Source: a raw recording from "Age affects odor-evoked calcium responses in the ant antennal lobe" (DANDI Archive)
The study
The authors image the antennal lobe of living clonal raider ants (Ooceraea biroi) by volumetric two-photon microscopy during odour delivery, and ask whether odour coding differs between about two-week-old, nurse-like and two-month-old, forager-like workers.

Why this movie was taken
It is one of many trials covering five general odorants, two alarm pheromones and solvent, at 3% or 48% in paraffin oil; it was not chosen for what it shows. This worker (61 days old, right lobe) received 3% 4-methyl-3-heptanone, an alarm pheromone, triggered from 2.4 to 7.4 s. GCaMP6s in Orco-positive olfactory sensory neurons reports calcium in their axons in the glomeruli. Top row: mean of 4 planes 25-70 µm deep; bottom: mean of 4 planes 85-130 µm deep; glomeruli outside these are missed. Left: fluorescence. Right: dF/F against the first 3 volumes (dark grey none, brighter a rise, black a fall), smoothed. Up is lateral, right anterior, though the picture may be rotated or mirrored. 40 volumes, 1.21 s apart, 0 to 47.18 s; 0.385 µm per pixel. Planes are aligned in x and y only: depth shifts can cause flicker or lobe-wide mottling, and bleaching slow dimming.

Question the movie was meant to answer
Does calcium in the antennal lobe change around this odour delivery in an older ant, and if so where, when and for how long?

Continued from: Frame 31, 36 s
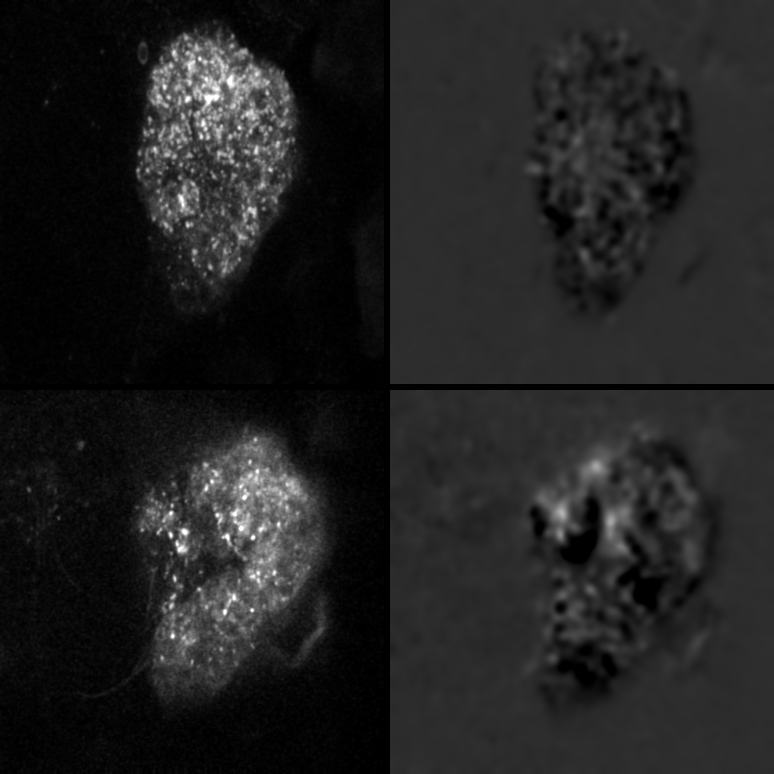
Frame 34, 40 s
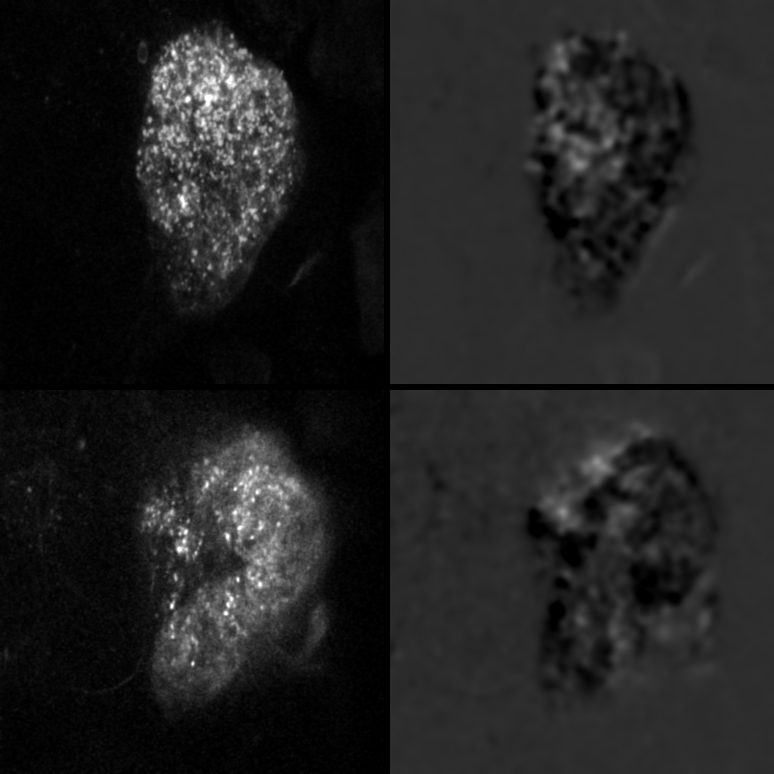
The deep lobe holds much the same arrangement for about three volumes, then shifts between 39 and 40 s, and the sensory axons still show no pheromone response about 32 s after the scheduled odour ended. Through the pause, the rise on the lateral border of the deep core and the curved fall posterior to it stay paired. Both then shrink in one volume as the core's edges sharpen, so displaced terminals explain the rise better than spontaneous firing. A spot on the posterolateral margin, raised since 33 s, brightens further at 39 s but dims into a thin edge streak by 40 s; it shows no slow, glomerulus-filling decay.

The superficial lobe does not share the whole pause: its mottling returns from 39 s, with central and posterior rises as at 35 s, and the small ring-shaped structure fades somewhat by 40 s. The curved structure beside the deep lobe broadens and dims as its superficial counterpart reappears, restoring some support for movement between depths. At 35 s the same superficial pattern accompanied the opposite exchange, so the brain probably tilts or deforms as well as moving in depth.

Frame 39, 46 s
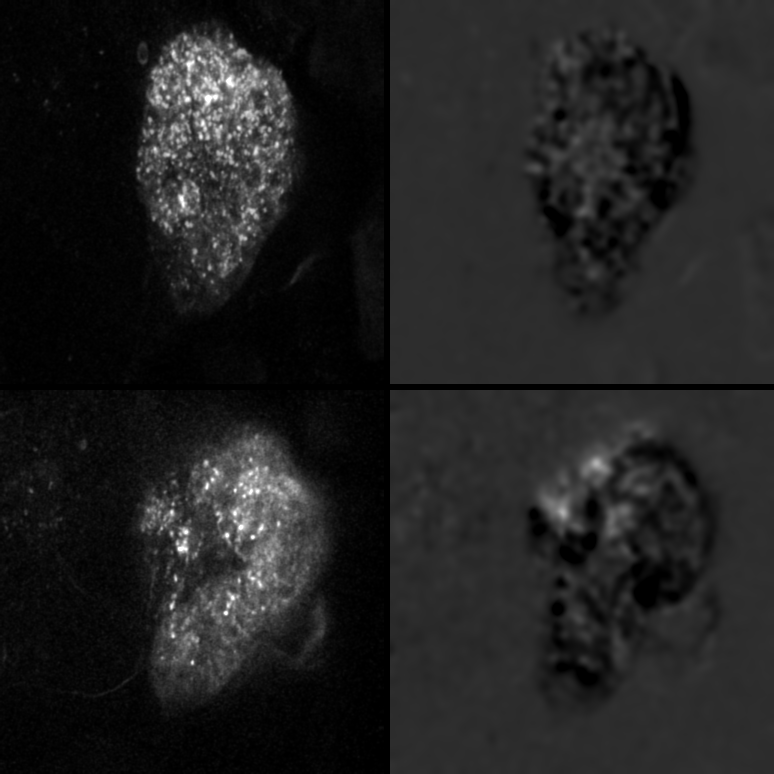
The brain keeps moving to the end of this interval, and the sensory axons still show no pheromone response about 39 s after the scheduled odour ended. The superficial lobe loses most of its mottling within one volume at 42 s and stays closer to its baseline pattern until 45 s. Moderate mottling then returns with a strong fall along the anterior margin, as if that edge had been displaced. Meanwhile the curved structure beside the deep lobe brightens at 44 to 45 s and then dims as its superficial counterpart shows a slight rise, again fitting movement between depths.

Two posterolateral rises in the deep neuropil weaken at 44 s and strengthen by 46 s. They border strong falls and vary alongside the motion, so shifted terminals are likelier than firing, though spontaneous input remains possible. The trial therefore gives no convincing evidence of odour-driven input, but motion, unsampled glomeruli or the low dose could hide a weak, sparse response.

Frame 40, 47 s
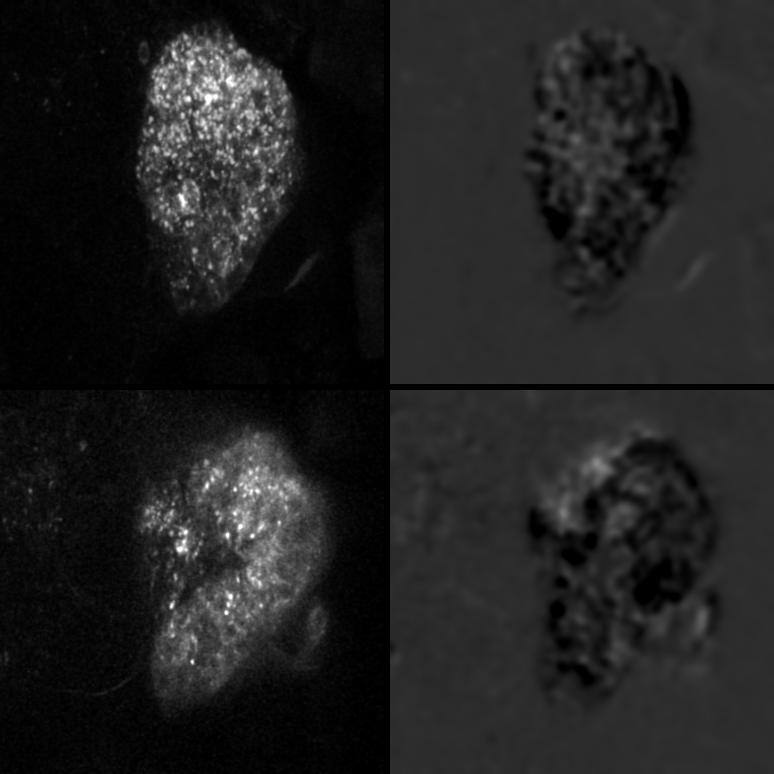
As the recording ends the neuropil is almost still, displaced from baseline, and the sensory axons show no pheromone response about 40 s after the scheduled odour ended. Only the tissue outside changes clearly: the curved structure beside the deep lobe goes from an arc to a narrow loop, with a rise flanked by an outer fall, while its superficial counterpart straightens and brightens slightly. Both gain signal together, so the exchange between depths is not strictly reciprocal, and one structure spanning both depths or two separate ones remain possible. It is bending or shifting, probably pulled by muscle or haemolymph.

The two posterolateral rises in the deep neuropil weaken but keep their places between strong falls. Calcium decay after spontaneous firing could contribute, but displaced terminals remain likelier. The falls along the superficial anterior margin and in the deep anteromedial neuropil persist. The labelled neuropil has also dimmed by about 8 to 9% since the start, probably from bleaching, part of it perhaps from displacement, which deepens the falls and could mask a small late rise. The trial shows no convincing odour-driven input in the sampled glomeruli, without excluding a weak or sparse one.

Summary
Orco-positive sensory neurons carry odour information from the antenna into glomeruli, where calcium entering their terminals accompanies transmitter release onto projection neurons and local interneurons. GCaMP6s shows only this input.

At 0 s the terminals already fluoresce as dense puncta superficially and around a dim core in the deep lobe. During the pheromone trigger (2.4 to 7.4 s), no glomerulus fills convincingly with calcium. A weak rise anterior to the deep core is plain at 4 to 5 s and reaches about 10% by 8 s. It then stays slightly raised, with changing shape, until the deep lobe rearranges after 31 s.

The brain instead moves, clearly from 5 to 7 s. From 10 to 31 s it fluctuates around one displaced arrangement, interrupted by a jump at 18 s that reverses at 19 s. At 33 s the deep terminals take up an arrangement like that of the 18 s jump, and from 34 s the superficial pattern turns over; both last to 47 s. Terminals and non-neuropil structures change together, so most dF/F rises and falls probably reflect tissue displacement, perhaps by muscle or haemolymph movement. The labelled neuropil also dims by about 8 to 9%, probably mostly from bleaching.

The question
This movie answers the question only partly. The sensory axons show no convincing odour-driven calcium rise in the sampled glomeruli, so no response site or duration can be assigned. The volumes from 2 to 13 s matter most. The only candidate, anterior to the deep core, is weak, was already brightening before the odour could act, shows no decay for over 20 s, and weakens when the tissue jumps. Yet in a second trial of the same pheromone in this ant, the same place brightened by about 18% from 5 to 11 s, and in an isopropanol trial it did not. The lobe moved in those trials too, so this is a lead and not a demonstrated response. The rises at 36 and 47 s lie elsewhere, come too late and border strong falls. Weak or sparse input, as earlier work in this species would predict, is not excluded, because motion, unsampled depths and the 3% dose could all hide it. One ant cannot address age.

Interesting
1. Brain movement increases at 5 to 7 s, within the scheduled delivery. The pheromone might have triggered a motor reaction, but movement also occurs before and long after, and this ant's brain moved during isopropanol as well, so confidence is low. Filming the antennae, mouthparts and legs across pheromone, solvent and blank trials would test this.

2. A curved structure anteromedial to the lobe appears at both depths and changes with the brain (18, 21, 35 and 47 s). It could be trachea or sheath pulled by muscle. That it moves is fairly certain; its identity is not. Over the whole recording its brightness at the two depths is not consistently reciprocal, so it may be one structure or two. Imaging unlabelled ants, a tracheal or muscle stain, and a finely spaced depth stack would identify it.

3. Terminals form rings in the medial deep neuropil at 27 s, and a superficial glomerulus has a bright centre inside a rim. Sensory axons may occupy different zones within different glomeruli, which would shape their contact with partner neurons. Confidence is low to moderate, because these are averages of several planes. Fixed-tissue imaging with synaptic and projection-neuron labels would test it.

